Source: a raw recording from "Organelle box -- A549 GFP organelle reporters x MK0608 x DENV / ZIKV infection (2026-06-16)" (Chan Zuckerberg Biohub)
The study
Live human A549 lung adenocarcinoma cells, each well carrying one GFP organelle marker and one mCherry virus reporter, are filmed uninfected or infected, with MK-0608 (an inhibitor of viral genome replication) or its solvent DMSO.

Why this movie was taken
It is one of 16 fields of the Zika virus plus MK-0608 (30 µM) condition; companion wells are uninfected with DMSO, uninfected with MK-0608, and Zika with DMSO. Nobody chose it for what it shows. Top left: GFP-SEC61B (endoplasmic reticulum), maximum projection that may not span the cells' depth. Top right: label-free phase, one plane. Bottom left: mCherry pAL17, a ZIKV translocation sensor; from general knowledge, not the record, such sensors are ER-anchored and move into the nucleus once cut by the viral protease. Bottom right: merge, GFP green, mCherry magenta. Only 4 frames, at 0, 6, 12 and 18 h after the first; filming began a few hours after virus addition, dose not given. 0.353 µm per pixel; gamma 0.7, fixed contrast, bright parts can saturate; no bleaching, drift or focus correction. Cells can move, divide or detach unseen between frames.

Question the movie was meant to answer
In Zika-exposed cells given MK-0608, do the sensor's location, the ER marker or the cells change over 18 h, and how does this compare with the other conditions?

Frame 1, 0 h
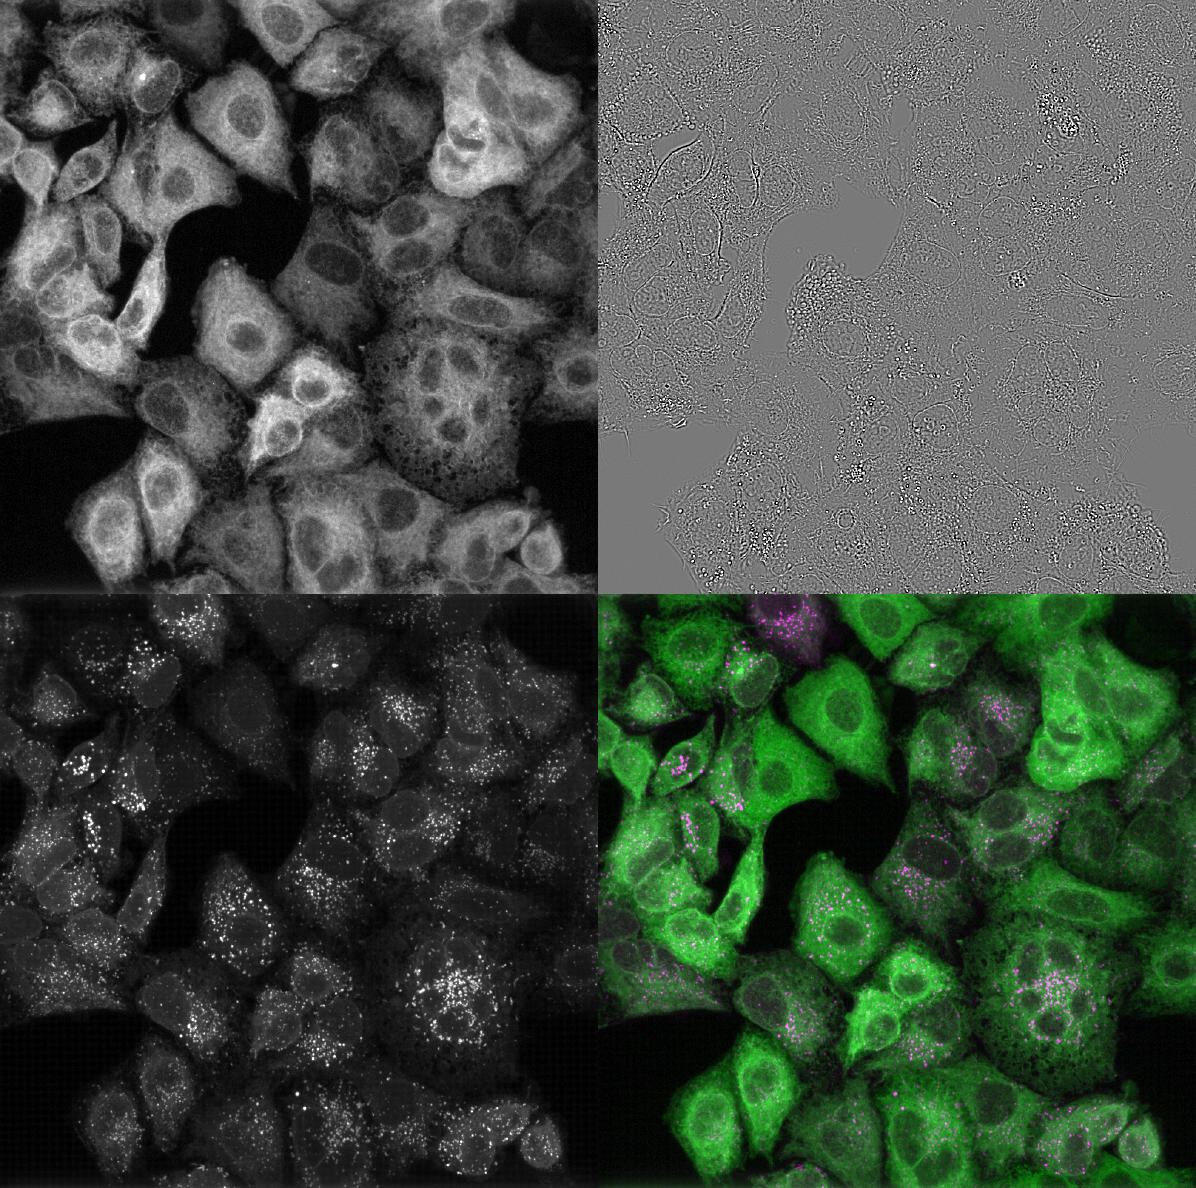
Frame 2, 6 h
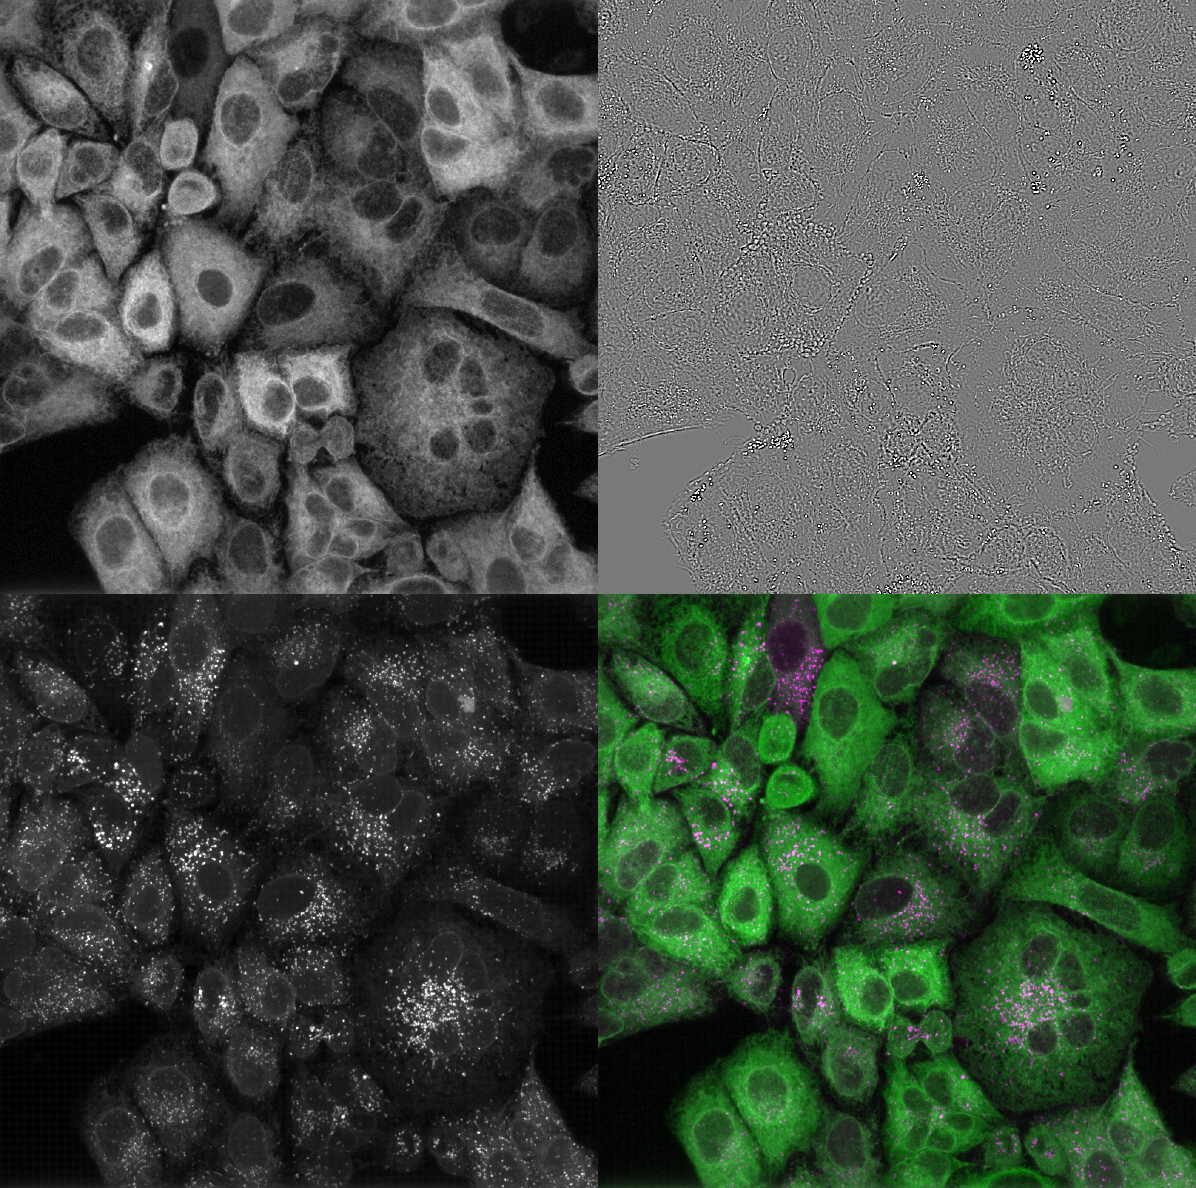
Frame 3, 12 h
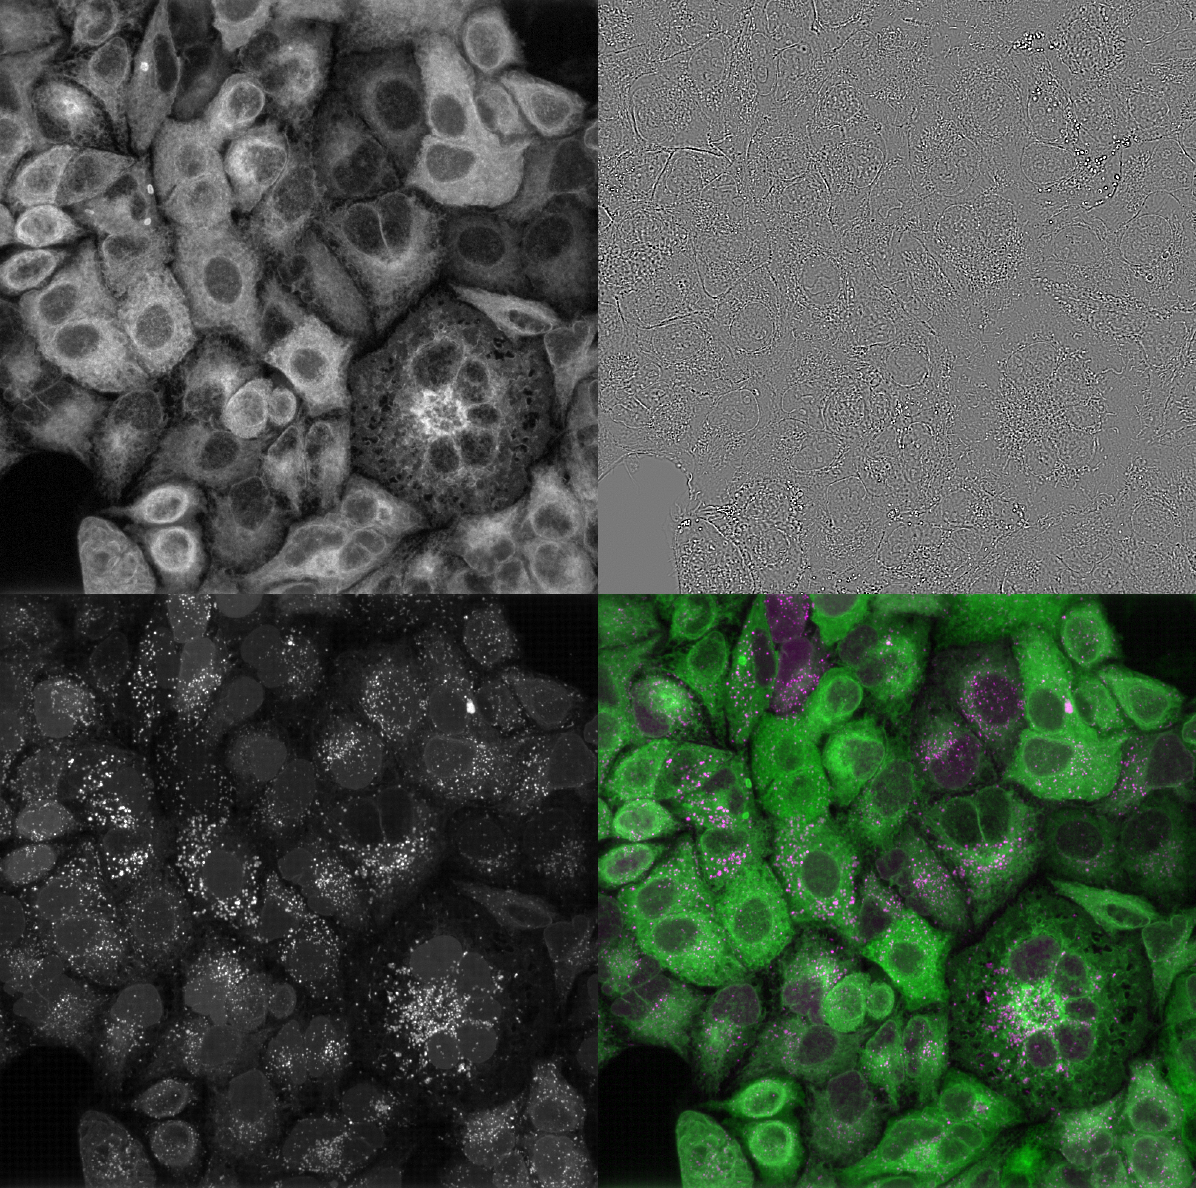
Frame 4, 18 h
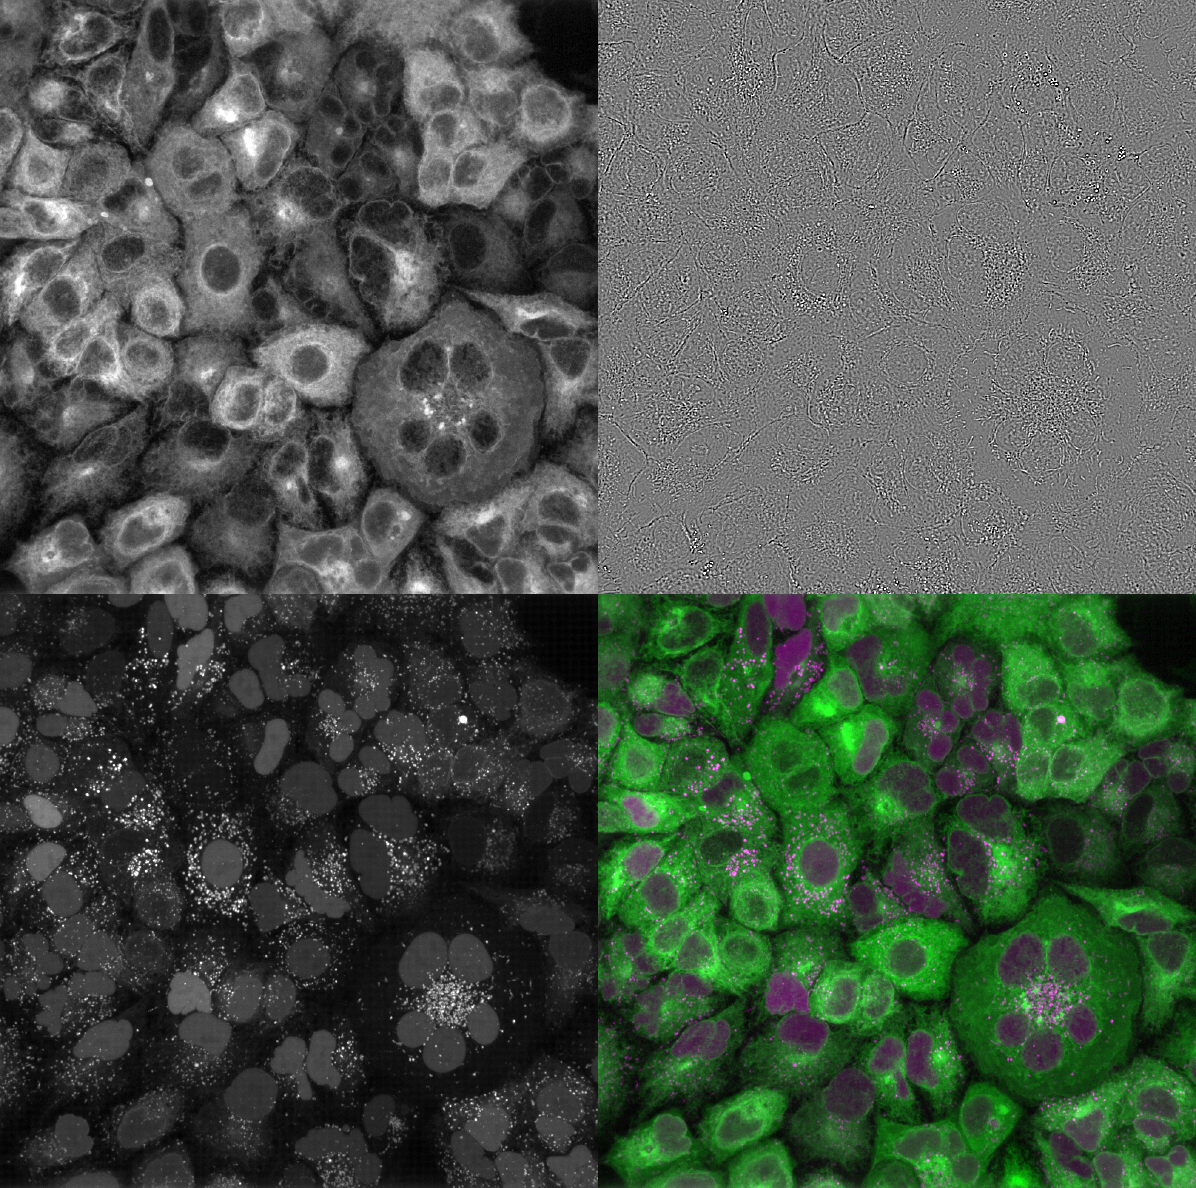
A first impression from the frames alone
Giant cell's coarse ER mesh resolves while its nuclei become strongly sensor-filled. Seen: at 12 h SEC61B forms a bright coarse mesh among the nuclei, where sensor puncta cluster. At 18 h the ER is smooth except for a few bright clumps at that centre, yet all nuclei are more filled. Most other remodelled cells go the opposite way and gain compact masses. Inference: the mesh may be a transient stress state, may disperse, or may be partly consumed by ER-phagy into the central lysosome-like cluster. Known from other work: flavivirus protease cleaves the ER-phagy receptor FAM134B, so clearance would be notable if protease is active.

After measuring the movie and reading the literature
Giant infected cell's ER mesh becomes small clumps
In one giant many-nucleus cell exposed to Zika virus and an antiviral drug, a bright net of endoplasmic reticulum between the nuclei gave way within 6 hours to a few small dense clumps while a virus sensor filled all five nuclei, which fits late, ordinary Zika remodelling better than recovery or digestion, although the cause was not tested.

Not tested here: viral RNA or protein, the full depth of the cell, any moment between 12 and 18 h, or lysosome inhibition. Cause is inference.

Seen, in one cell: a giant A549 cell with five nuclei, given Zika virus and MK-0608, forms a coarse central ER mesh at 12 h. By 18 h bright central ER falls from 1014 to 211 px at a fixed threshold, and the very brightest area from 256 to 91 px. Six small clumps remain, the outer ER smooths and 5 of 5 nuclei gain sensor, median about 84 to 142. Neighbouring brightness is steady, so this is not a field-wide artefact. A maximum projection that may not span the cell could still hide part of the mesh, and the cell rounds as its footprint shrinks, which may explain the smooth periphery.

The reader contrasted this with other cells. Of 8 Zika+DMSO cells followed by eye, chosen for having a central mass, contrast rises from 6 to 12 h in 7, and bright area lies below its earlier peak at 18 h in 7. Two shrink to small clumps much as here; five keep one larger mass. None shows the same honeycomb mesh. One neighbour in the drug field gains clumps at 18 h where a looser mesh stood. Another giant cell, without drug, gains smooth ER, filled nuclei and compact bodies, but no mesh was caught. By eye neither of two uninfected fields shows this, although automatic detectors score some uninfected cells (8 of 55 and 3 of 35 blobs with a clump, against 28/53, 15/46 without drug and 21/67, 12/78 with it). The drug fields' nuclear index rises only at 18 h, to 151, against 215-233 without drug.

I read this as late, ordinary viral ER condensation with some loss of bright ER, about 60%. The fall in the brightest area counts against pure condensation and leaves room for dispersal (15%). ER-phagy is weak (8%): bright ER lies on sensor puncta no more than chance, 0.13 against 0.175, while a planted 15% overlap is detected. Projected centre GFP does fall 32%, and acid-quenched GFP would be missed. The cited FAM134B cleavage predicts less ER-phagy.

No paper accompanies the data. The nearest work, live imaging of Zika clusters merging near the nucleus (PMC10754076), covers the general process; there compartment area grows, while here it shrinks. What is left as new is one giant cell under inhibitor, with a transient honeycomb mesh and five nuclei filling together. Z-stacks every few minutes with dsRNA staining and a dose series would decide.

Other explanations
1. Dispersal or recovery of a transient state, the clumps being a residue (about 15%). For: centre GFP returns to its 6 h total, bright area falls at every fixed threshold, outer ER smooths. Against: discrete clumps are new (area above 750: 0 px at 6 h, 91 px at 18 h), nuclear sensor still rises, and signal outside the centre does not gain.
2. Projection depth or change of cell shape (about 12%; likely contributes to the smooth outer ER). For: footprint falls from about 26,500 to 22,000 px, outline rounds, periphery brightens; the projection may not span the cell, so part of the mesh could lie out of range. Against: does not readily make discrete clumps or fill nuclei.
3. ER-phagy into the central puncta (about 8%). For: projected GFP falls 32% at the centre and 10% over the cell. Against: bright ER on puncta 0.13 against a rotation null of 0.175 (5-95% 0.13-0.22) at 18 h, and 0.19 against 0.23 at 12 h. Positive control: moving only 15% of bright ER pixels onto puncta gives 0.26 (18 h) and 0.30 (12 h), above the null range, so the test would catch modest overlap. At 0 and 6 h the correlation was higher (r 0.41, 0.24; overlap 0.32 against 0.18 at 0 h), before the mesh, when ER and puncta share the perinuclear zone. The puncta are also present in uninfected cells. GFP quenched in lysosomes would be missed; puncta identity is not known.
4. Drug effect without virus, or nuclear-envelope opening at division (about 5% together). Uninfected fields lack filled nuclei by eye, but one uninfected MK field only.

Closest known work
Nearest: PMC10754076 (opened). Live SIM of Zika-infected HeLa with an ER marker: several ER clusters grow, merge and converge near the nucleus at about 16-28 hpi; NS1-4B is enough, so NS5 may not be directly needed. Same: ER gathers near the nuclei through multiple clusters. Differs: there total compartment area grows, whereas here bright area shrinks from 12 to 18 h; no polymerase inhibitor or giant cell in the passages read.
PMC7708840 (opened): fixed U87 cells with Sec61beta-GFP; Zika makes a dense central tubular matrix with dsRNA. One time point.
PMC9640912 (opened): ER-anchored, protease-released nuclear reporter with an ER marker in live DENV cells; nuclear signal correlates with perinuclear ER intensity.
PMC4862633 (opened): 7-deaza-2'-C-methyladenosine (MK-0608 by general knowledge) inhibits Zika in Vero cells. No ER imaging.
PMC13392929 (opened): review; DENV/ZIKV protease cleaves FAM134B and suppresses ER turnover, citing Lennemann and Coyne 2017 (PMC5324851, tried, not available).
Abstract or opening only: PMC8435300, PMC6199859, PMC6508626, PMC11271582.

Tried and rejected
A 2.5x-periphery threshold: rejected, the dim periphery at 0-12 h puts nearly the whole centre above it; replaced by fixed thresholds. Field compact-area fraction and the 'filled nucleus' detector: not specific, both score in uninfected fields. Area above 0.6 of peak: depends on the peak, so reported beside fixed thresholds. A check failed on array size. The 'nuc mCh open' readout in a check mixes puncta with nuclei and is not used. An earlier reading that brightness is simply conserved and condensed was narrowed after fixed thresholds fell. Phase: five nuclei and a granular centre, no death at 18 h; one plane. Puncta overlap: no excess at 12 or 18 h, with a working positive control.

